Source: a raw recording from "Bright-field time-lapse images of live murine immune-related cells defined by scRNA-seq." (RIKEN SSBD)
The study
The depositors filmed single live mouse cells without labels, then isolated them with an automated cell picker and profiled them by single-cell RNA sequencing, which gave each cell its type. One set covers three cell lines (T cell, leukemia, hematopoietic progenitor); the other covers primary CD4+ T, CD8+ T and B cells from blood.

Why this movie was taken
It is one of many recordings in a collection pairing each cell's images with its sequencing-defined type; it was not chosen for a particular event. This cell was assigned to the leukemia line; that the lines were imaged as a mixture is inferred from the file name. Greyscale bright field, one focal plane, Nikon Ti2-E, 20x objective; brightness is optical contrast and depends on focus, not a reporter. 30 frames, 1 min apart, 0 to 29 min. The field is 32 x 32 µm, enlarged 4x from 100 x 100 pixels (0.08 µm per pixel as shown), with fixed contrast and no frames dropped or averaged. The crop appears re-centred on the cell in each frame, so travel cannot be measured. No treatment, stimulus or control is recorded; medium, temperature and substrate are unknown.

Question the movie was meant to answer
None is stated for this movie; what can be seen of the cell's shape, outline and internal texture over 29 minutes, and does any of it change?

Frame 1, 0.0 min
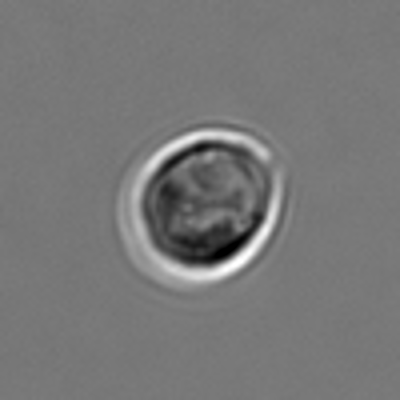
The system is a single mouse leukemia-line cell, a transformed blood cell whose type was assigned afterwards from its own transcriptome. Blood cells of this kind usually grow in suspension. Cortical actin and myosin under the plasma membrane hold them nearly spherical, and a large nucleus fills much of the interior, leaving a narrow rim of cytoplasm with mitochondria, vesicles and sometimes lipid droplets. That cortex can also loosen locally into blebs, ruffles or a leading edge, so outline and texture over half an hour can show whether the cell rests, polarises, divides or deteriorates. Nothing is added to provoke it, so the recording samples spontaneous behaviour.

At the start the cell is rounded and slightly oval, about 11 by 9.5 µm, with no uropod, cleavage furrow or distinct bleb, which suggests fairly even cortical tension and little or no spreading. Its sharp, refractile edge fits an intact cell that is denser than the medium, though without a viability dye this is not proof. The two ends of the cell already look different: the bright border is interrupted near one end of the long axis, while around the opposite end a faint second outline lies about 1 µm outside the first. A shallow out-of-focus bulge could give that band, as could a cell lying slightly tilted in the focal plane, which would also explain the gap facing it. Inside, paler rounded areas lie among darker patches and a few small bright granules. The nucleus probably accounts for part of this pattern, but no nuclear boundary can be assigned confidently from one unlabelled plane.

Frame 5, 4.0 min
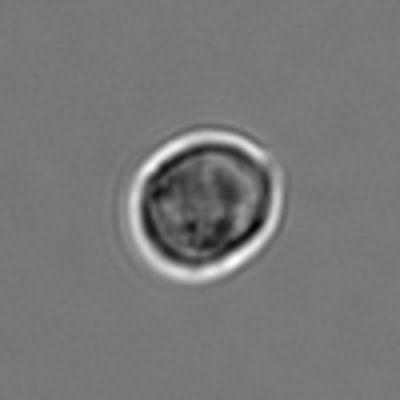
The cell holds its overall shape steady while its contents keep rearranging, as expected of a living, unpolarised blood cell whose cortex stays under fairly even tension. It remains about 10 µm across, and its long axis shifts by no more than about 10°. Its flank gets slightly straighter and more angular, but no distinct bleb, protrusion or furrow appears, so any cortical remodelling is slight. The blurred band at one end thins at 1 to 2 min, returns at 3 min and thins again by 4 min. The break in the border keeps its place at the other end but opens and narrows in step with the band. Two opposite ends changing together favours slight tilting or a focus change over a bulge at one of them.

Inside, the pattern is partly kept from minute to minute but drifts steadily away from where it began. A rounded dark body ringed by paler material stands out at 1 min, then loses its outline by 2 min. The dark crescent beneath one flank thins after 1 min and stays thinner. Motor-driven organelle movement and cytoplasmic stirring probably contribute, and the rounded body could be a nuclear lobe, nucleolus or vacuole. The same small shifts in focus or tilt could also bring different layers into view. The nearly steady long axis argues against much in-plane rotation.

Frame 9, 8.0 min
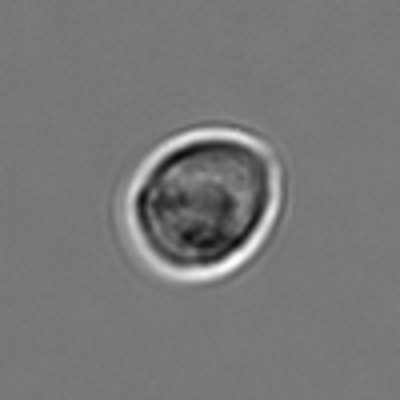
The cell keeps a stable overall layout while its contents shift within it, so the minute-to-minute changes noted earlier are not wholesale mixing. Dark material stays gathered near one flank and in a second patch along an adjacent side, though its granules separate and merge in appearance. These may be organelles crowded into cytoplasm beside an off-centre nucleus. A pale arc around a broad grey interior is clearest at 5 to 6 min, then breaks up. It could follow part of a nuclear edge or the cytoplasm beside it, but one unlabelled plane cannot decide.

The cortex still holds the cell compact, with no distinct bleb, furrow or lasting protrusion. Along one side the border widens into a faint, blurred band by 6 min and mostly narrows again by 8 min. A shallow out-of-focus bulge, or slight tilting of the cell, could each explain this. The break in the border softens by 8 min as the outline becomes slightly more egg-shaped, which favours a dependence on local curvature or focus over a fixed gap.

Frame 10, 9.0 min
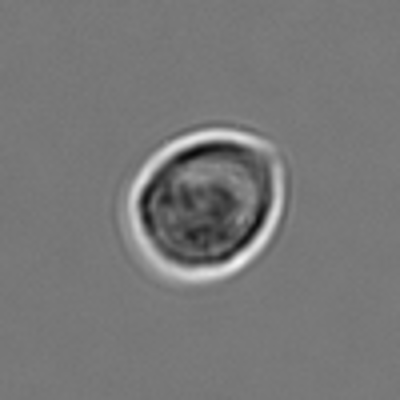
The cell draws one end of its long axis into a blunt corner while the rest of its surface stays smooth, so its cortex is probably no longer under quite even tension. At 8 min that end was rounded; by 9 min the two flanks meet there at a sharper angle, and the border is faint at the tip. Local loosening of cortical actin, or a small actin-driven ruffle, could push the membrane out there. A slight tilt of an already uneven cell could look the same, and one minute is too short to call this polarisation.

Inside, the dark clump near the opposite flank becomes paler and more broken up, while short dark streaks stand out nearer the centre. Organelles may have spread apart or moved out of the focal plane. The dark material still lies in much the same regions, so the overall layout persists.

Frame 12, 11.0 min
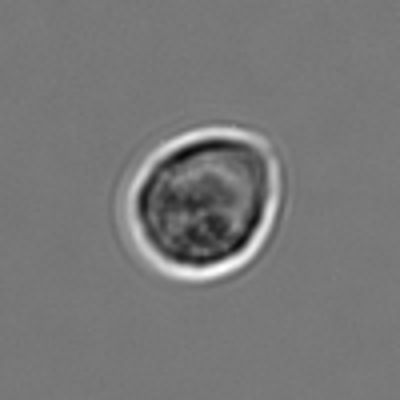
The cell holds its blunt corner through 11 min without growing it into a leading edge or a bleb. The border at the tip opens and dims at 10 min, then brightens by 11 min, but the corner's angle and reach hardly change. The brightening is therefore more likely a slight change in tilt or focus there than a real rounding by actin and myosin. The cell stays egg-shaped, and a cortex that yielded a little at this end and then held would look this way.

Inside, the dark material re-forms denser patches: a curved group at 10 min becomes, by 11 min, a band across the middle and a compact clump nearer one flank, with a pale arc again bordering the broader grey area. Organelles may be regrouping beside the nucleus, but a change of focal layer could give the same pattern. The region behind the corner stays largely free of dark clumps, so the off-centre layout persists, with no sign of division.

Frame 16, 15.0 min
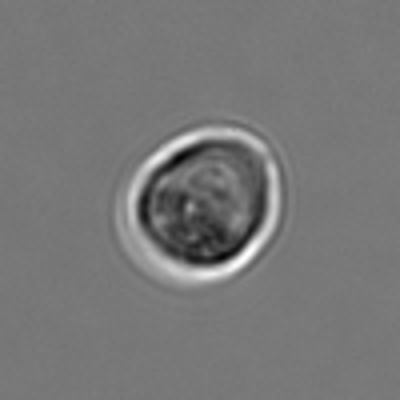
The cell now sorts its contents more clearly into two zones, with a smooth grey region behind the blunt corner and dark granular material crowded toward the opposite end. The band across the middle at 11 min breaks up by 13 min, and the dark clumps then lie mostly in that far half. An off-centre nucleus with mitochondria and vesicles packed beside it would give this layout, though no nuclear edge is certain. Within the smooth zone a rounded grey body with a pale rim emerges at 13 min, is clearest at 14 min and blurs by 15 min. It could be a nuclear lobe, a nucleolus or a vacuole passing through focus.

The corner lasts through 14 min and then starts to draw in: by 15 min its tip has receded by about 0.3 µm and the end is blunter, as if cortical tension were flattening it. The border opposite it broadens at 12 min, narrows at 13 min, and is broad again at 14 to 15 min, which fits slight tilting or a shallow, reversible bulge. The cell looks asymmetric, but without a leading edge or uropod this is not established polarity.

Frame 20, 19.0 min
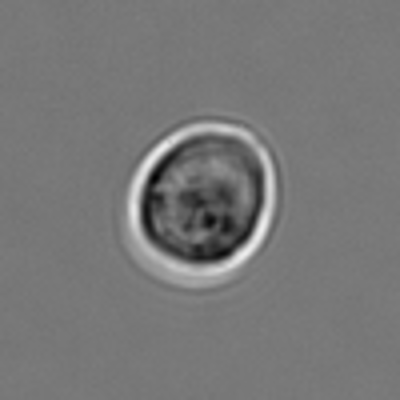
The cell keeps its two-zone layout through 18 min while it rounds its corner and begins to turn in the plane of view. At 16 to 17 min that end is rounder and the border is bright nearly all round, so the corner was a shape lasting several minutes. From 16 min the corner, the opposite end and the contents all begin to swing the same way, by nearly 20° at 19 min. The whole cell is therefore turning. A weakly attached cell could be turned by its own cortex working against the dish, or passively by slight flow.

At 18 min the border dims at the corner while the opposite end gains a second, blurred outline about 1 µm outside the first, which shrinks and shifts along the edge by 19 min. Opposite sides changing together favours slight rocking of an uneven cell, though a shallow, reversible bulge out of focus remains possible.

The rounded body reappears in the smooth zone at 17 min, 3 to 4 µm across with a sharp pale rim, then fades. Its return suggests a persistent structure passing through focus, perhaps a nuclear lobe or vacuole; that size would be large for a nucleolus. By 19 min compact dark clumps lie nearer the centre, blurring the zone boundary, through organelle movement or the same rocking.

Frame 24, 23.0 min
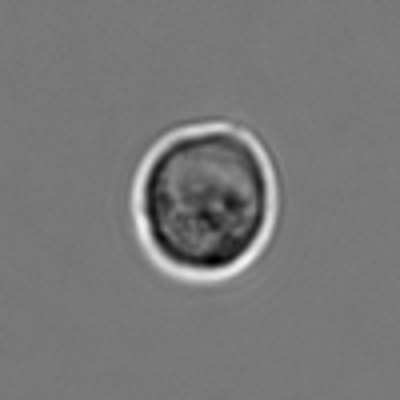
The cell turns in plane by a further 25 to 30° or so between 19 and 23 min, and its corner is carried round with it. The corner, the opposite end and the long axis all swing the same way, so the corner is not wandering through the cortex. A rounded cell held only loosely could be turned by its own cortex or by slight flow, and nothing here separates the two.

The blurred outer band does not turn with the cell. At 20 to 22 min it stays on nearly the same side of the field, so it comes to lie along a flank and no longer directly opposite the corner, and by 23 min it is gone. A bulge fixed in the membrane should have been carried round, so this favours tilt, focus or the direction of the light. A shallow bulge that re-forms at a new place on the surface remains possible. At 23 min the corner's border stays dim without the band, so the two do not always change together.

Inside, a dark cap about 3 µm wide forms beneath a pale arc at 20 min, is densest at 21 min, and breaks into separate clumps by 23 min. It may be organelles crowded against the nucleus, or a nuclear feature passing through focus. The smooth zone broadens again behind the corner, so the two-zone layout outlasts these rearrangements.

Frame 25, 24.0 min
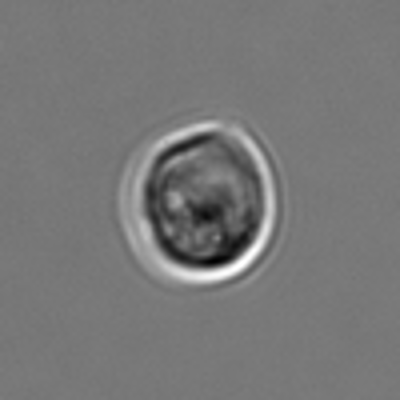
The cell becomes more asymmetric again within a minute, while turning several degrees farther the same way. Its corner looks sharper, the flank beside it straightens, and the blurred outer band returns, roughly 1 to 1.5 µm wide, along the neighbouring flank. A patch of weaker cortex that bulges and is pulled back repeatedly could do this, with actin and myosin tension straightening the flank next to it. But the band reappears on the same side of the field as before although the cell beneath it has turned. The tip dims as the band strengthens, and faint fringes also strengthen on the far side, so tilt or a focus change is the more economical reading.

Inside, the separate dark clumps give way to one compact mass near the centre, about 2 to 3 µm across, while a pale spot appears near the banded flank. Organelles may have gathered beside the nucleus, or a different layer is in focus. The smoother zone still lies behind the corner, and nothing suggests division or breakdown.

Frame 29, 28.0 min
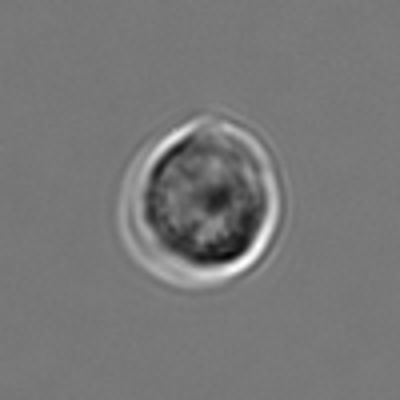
The cell now holds its pointed end for at least four minutes while its opposite side keeps changing, so the point is a real feature of the outline and not just the counterpart of the band. The cell's in-plane turn reaches about 55° by 25 min and then stops; the outline may swing back slightly by 28 min, though the cell is now nearly round and the angle less certain.

The outer band lies at the end opposite the point at 25 min and narrows at 26 min, yet the point stays. The band is back along the neighbouring flank at 27 min, and by 28 min it is a distinct second outline about 1.5 µm outside the first, with no granules between. A thin, organelle-poor bulge or ruffle above or below the focal plane would look like this, with cortical actin and myosin repeatedly yielding and contracting. It shifts back and forth and does not travel steadily round the cell. At 28 min the border also thins on the far side and the inner pattern changes abruptly, so a change of tilt or focal layer is at least as likely.

Inside, the compact dark mass persists near the centre, loosening at 26 min and tightening again. A rounded body about 3 µm wide re-emerges by 25 min, clearest at 27 min, then is lost. It lies to the same side of the point as the body at 14 and 17 min once the turn is allowed for, again suggesting a lasting structure passing through focus. The cell remains intact and shows no furrow.

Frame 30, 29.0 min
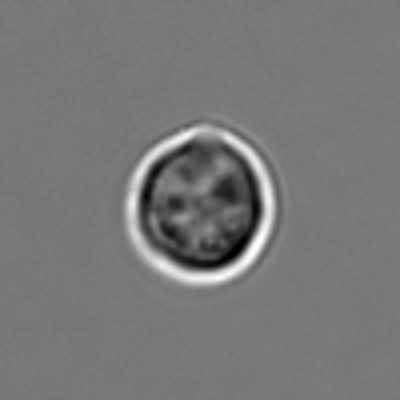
The cell ends the recording compact and nearly round with a short blunt point, so its surface asymmetry has again proved partly reversible. Within a minute the second outline along the flank disappears, leaving one continuous bright border, and the point becomes shorter and broader, though its tip stays dim. Actin and myosin could have pulled in a shallow bulge and partly flattened the point. However, the border and the dark rim inside it become more even all round at once, which suggests that focus or tilt changed too.

Inside, the compact central mass is replaced by separate dark patches, the largest nearer the flank opposite the vanished band. Organelles may have dispersed, or another layer is in view. The two-zone layout is now indistinct, so it was not fixed. Over 29 minutes the cell stayed intact, without dividing, spreading or establishing clear polarity.

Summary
The cell, assigned to the mouse leukemia line from its transcriptome, behaves like an intact blood cell: cortical actin and myosin probably keep it compact while its contents move within. It stays roughly 10 µm across inside its bright border, without dividing or spreading. At 0 min its border is interrupted at one place and a blurred band already lines the opposite side. By 9 min the interrupted region is a blunt corner, which lasts to 14 min and is drawn in by 16 to 17 min. Between 15 and 25 min the whole cell turns in the plane of view by about 45 to 55°, carrying the corner with it. The corner then stands as a point, short and blunt by 29 min. The band comes and goes, clear at 0, 15, 18, 24 and 28 min and absent at 23 and 29 min, and does not turn with the cell. Inside, a smooth zone lies behind the corner at 13 to 18 min, with granules crowded opposite. A compact central mass appears at 24 min, and separate dark patches replace it by 29 min. Local cortical yielding and organelle movement could explain the shape and texture changes, but tilt and focus clearly contribute.

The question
The movie partly answers it. The cell's shape, outline and texture are visible throughout, and all three change. The shape goes from slightly oval (0 min) to cornered (9 to 14 min), rounder (16 to 17 min), pointed (24 to 28 min) and nearly round with a short point (29 min). The outline gains and loses a blurred band, most sharply between 28 and 29 min. The texture goes from two zones (15 min) to a central mass (24 min) to separate patches (29 min). These changes are small for the line: two of three other leukemia-line cells in the collection stretch to nearly twice their width within half an hour, whereas this one never exceeds about 1.2. What remains unanswered is cause: one unlabelled plane cannot fully separate cell activity from tilt or focus, identify organelles, or show any feature specific to leukemia cells. Re-centring also hides travel.

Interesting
1. The cell turns as a whole. Its corner, opposite end and inner pattern swing the same way by about 45 to 55° between 15 and 25 min, then stop. I am confident of the turn but not of its cause: weak attachment with an active cortex, or passive flow. Uncropped fields with beads fixed to the dish and drifting in the medium, with and without blebbistatin, would test it.

2. The cell's outer band keeps to the same general side of the field while the cell turns beneath it, and from minute to minute it tends to strengthen as the corner's border dims. This points to tilt, focus or light direction more than to a fixed patch of weak cortex. A shallow bleb is not excluded: blebs elsewhere expand in 10 to 30 s and retract in 1 to 2 min (PMC4632591), so one could come and go between frames. A membrane dye with fast z-stacks would separate a bulge from optics.

3. The cell repeatedly shows a rounded body about 3 to 4 µm wide behind the corner (14, 17, 27 min), each time to the same side of it once the turn is allowed for. That makes one lasting structure, such as a nuclear lobe or vacuole, more likely, though not certain. DNA and vacuole dyes imaged in three dimensions would identify it.

